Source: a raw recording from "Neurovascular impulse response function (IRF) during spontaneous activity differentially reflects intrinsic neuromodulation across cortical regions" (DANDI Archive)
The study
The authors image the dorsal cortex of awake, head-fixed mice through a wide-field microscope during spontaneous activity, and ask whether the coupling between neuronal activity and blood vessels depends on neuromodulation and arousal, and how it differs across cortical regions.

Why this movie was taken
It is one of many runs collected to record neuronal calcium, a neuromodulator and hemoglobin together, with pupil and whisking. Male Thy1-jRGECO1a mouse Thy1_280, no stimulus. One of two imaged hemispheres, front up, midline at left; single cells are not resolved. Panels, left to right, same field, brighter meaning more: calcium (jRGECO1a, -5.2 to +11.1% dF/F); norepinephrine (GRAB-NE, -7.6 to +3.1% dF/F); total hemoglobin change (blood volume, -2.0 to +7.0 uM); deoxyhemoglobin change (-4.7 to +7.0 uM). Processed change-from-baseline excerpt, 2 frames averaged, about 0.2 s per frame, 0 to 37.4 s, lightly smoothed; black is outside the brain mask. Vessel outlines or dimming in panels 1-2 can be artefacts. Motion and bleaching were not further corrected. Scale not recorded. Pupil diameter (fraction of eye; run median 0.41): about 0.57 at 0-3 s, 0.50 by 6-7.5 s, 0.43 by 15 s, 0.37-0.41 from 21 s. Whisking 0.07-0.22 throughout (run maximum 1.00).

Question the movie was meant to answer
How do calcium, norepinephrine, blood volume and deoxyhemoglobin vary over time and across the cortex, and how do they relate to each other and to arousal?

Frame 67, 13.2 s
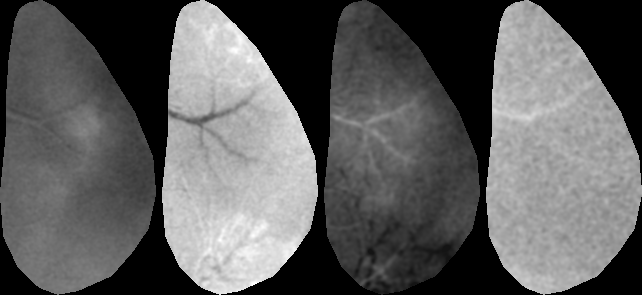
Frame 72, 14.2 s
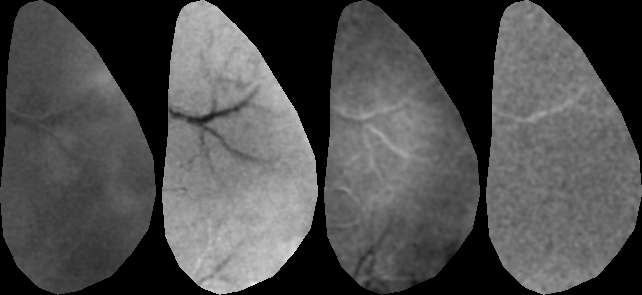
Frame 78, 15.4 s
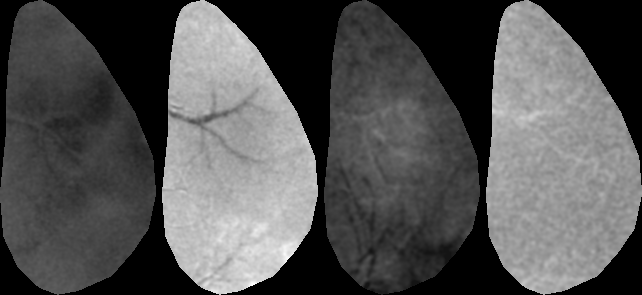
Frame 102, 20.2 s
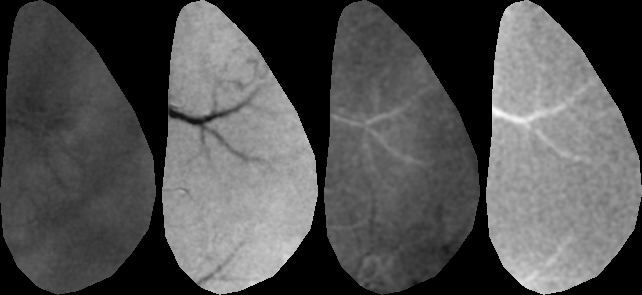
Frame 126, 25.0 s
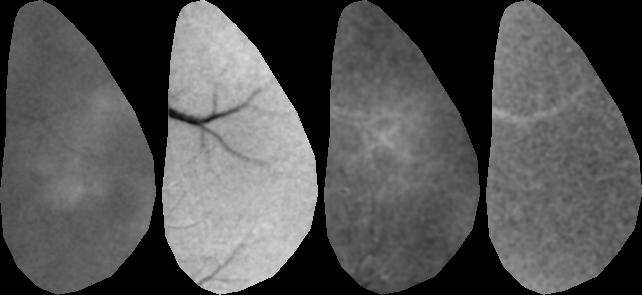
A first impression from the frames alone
Abrupt medial-posterior calcium rises land almost on the deoxyhemoglobin peaks, as if each reactivation marks the bottom of an oxygen deficit. The notes time broad calcium jumps at 13.2, 17.6, 19.6, 22.0, 24.0, 30.4 and 36.6 s and deoxyhemoglobin peaks near 13.4, 17.6, 19.6, 22.2, 24.0, 30.6 and 36.6 s, so all but the 34.0 s event fall within about 0.2 s. Neurovascular coupling predicts that deoxyhemoglobin falls after firing, but does not by itself require firing to restart at the trough of oxygenation. Three readings compete: each reactivation ends the deficit with a very short lag; one periodic event (a breath, sigh, blood-pressure wave or brainstem drive) both activates cortex and restores oxygen; or imperfect hemoglobin correction leaks deoxyhemoglobin into the calcium signal. The rises are regional (medial and posterior) while deoxyhemoglobin is nearly uniform, and deficits at 4.8 and 10 s show no such jump at their peaks, which argues against pure leakage. The match was made by eye in one excerpt.

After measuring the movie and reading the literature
Brief activity bursts often precede oxygenation recovery
In one 34-second stretch from one mouse, 11 of 12 brief bursts of cortical activity, which fell in moments of slightly more whisker movement, were followed within about a second and a half by a drop in deoxygenated blood, so bursts tended to sit at its peaks; the pattern did not hold reliably in five other recordings.

What counts against the finding comes first. In five other movies, including one of the same mouse and another inferred to be, calcium jumps did not sit at deoxyhemoglobin (HbR) peaks (0 of 5), and HbR falls after jumps did not exceed chance in any (23 of 46 jumps, about 17.5 expected). What follows concerns one clip.

In that clip the coincidence is real. All seven named jumps lie within 0.2 s of an HbR peak, though they were chosen by eye. Automatic detection finds 12 jumps, 8 of them at peaks (null mean 2.4, p=0.006). HbR falls by at least 0.8 uM within 1.4 s of 11 of 12 (null mean 6.2, p=0.006).

A peak is where a rise turns into a fall, so activity that is followed by a fall will mark peaks without any oxygen trigger. Past medial calcium predicts held-out HbR (r=0.77, or 0.57 unfiltered, both above chance), while future calcium, in the same test, does not (-0.21 and -0.24). The prediction reproduces locking for the seven named jumps in most versions, but not significantly for all 12 (p 0.08-0.33), so ordinary coupling explains the waveform better than the complete event timing. In the other movies past and future calcium are often not separable, and in rec_16124022, band-passed, only the future one is significant.

The first reader did not use whisking. Bins with a jump have nearly twice the whisking of the rest (0.156 against 0.086). The jumps are probably small fidgets; that fidgets drive cortical and vascular signals is established, and the nearest opened study shows the same coupling in the same mouse line. Whisking came only in 1.5 s bins, so its order relative to the jump is untested.

A shared systemic event remains a serious rival: HbR is 98% one global waveform and its map does not match calcium, and breathing can oxygenate the whole cortex. Respiration and blood pressure were not supplied. Leakage is unlikely, because calcium falls with HbR around vessels, but an inert-fluorophore test cannot be run. A crude motion proxy was mixed: not raised at jumps in one panel (p=0.35), raised in the HbR panel (p=0.006), where vessel contrast confounds it.

I read this as probably a movement-linked neurovascular response in one clip (about 60%). Cause is inferred, not shown, and the low-oxygen trigger has little support (about 4%). The source paper could not be read; its record describes calcium-to-hemoglobin response functions in general.

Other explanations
1) Common fidget, respiratory or autonomic event that both activates cortex and oxygenates blood: about 27% as main cause, likely a contributor. For: HbR is 98% one global waveform; calcium/HbR-fall maps r=-0.15; HbR SD 1.07 vs HbT 0.46 uM; whisking; respiration alone can raise oxygenation globally. Against: HbT usually rises too and matches calcium weakly in space (r=0.37). Needed test, cannot be run: respiration and blood pressure traces.
2) Oxygen deficit triggers the jump: about 4%. Against: 0 of 5 other movies; HbR had already turned down over the 0.6 s before 4 of 12 jumps (6.6, 10.6, 14.4, 34.2 s); unaccompanied peaks at 4.6, 10.0 and 32.8 s; HbR does not anticipate calcium in this clip. For: residual clustering in some fits. Needed test, cannot be run: manipulating oxygen or activity.
3) Leakage of hemoglobin into calcium: about 3%. At vessels calcium falls as HbR rises (-0.17% per uM), the wrong sign; jumps are regional. Needed test, cannot be run: inert fluorophore or raw fluorescence.
4) Motion: about 2%. A crude shift proxy was not raised at jumps in the norepinephrine panel (p=0.35) but was in the HbR panel (0.84 vs 0.65 px, p=0.006), and was uncorrelated with calcium steps (r -0.02, 0.05). The HbR proxy is confounded by vessel contrast, so motion is not excluded.
5) Excerpt or selection effect: about 4% for the clip, but it failed to repeat.

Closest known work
Nearest, PMC10592480 (opened, passages): wide-field Thy1-jRGECO1a with HbO/HbR/HbT in awake mice; twitches activate broad sensory regions, locomotion-linked neuronal rises come with HbT and HbO up and HbR down, consistent with gamma-HRF convolution. Same preparation and coupling. Differs: no analysis of events at HbR peaks in the passages read.
PMC8802326 (opened, passages): fidgets, including whisking, drive much of spontaneous hemodynamics and can change respiration and oxygenation. Same cause proposed; no peak timing.
PMC6893036 (opened, passages): oxygenation follows respiration and rises globally in locomotion even with neural activity blocked; supports the systemic rival.
PMC11177117 (opened, passages): dual-fluorescence system, crosstalk and photoswitching; artefacts only.
PMC8282088, PMC12715225, PMC13447528: not opened.
Left as new: only that whisking-linked jumps sat at HbR peaks in one clip.

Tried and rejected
Leakage by vessel-neighbour slopes: wrong sign. Local spatial match of calcium and HbR: absent. Repeat in other movies: peak locking absent, post-jump falls not above chance. Pooled cross-mouse kernel: waveform yes, locking no. Future-calcium control and unfiltered refit: run; past wins in this clip, not in all movies. Fixed metronome: weak autocorrelation. Motion proxy: mixed. Panel 2 not used as norepinephrine at this timescale: it mirrors HbT (r=-0.93).
Processing: two-frame averaging limits timing to 0.2 s and mild smoothing cannot create second-scale locking; my zero-phase filter was checked by the unfiltered refit. The authors' hemoglobin correction could shape calcium, but vessel slopes have the wrong sign. Excerpting is the main danger: one 34 s stretch chosen for changing pupil.

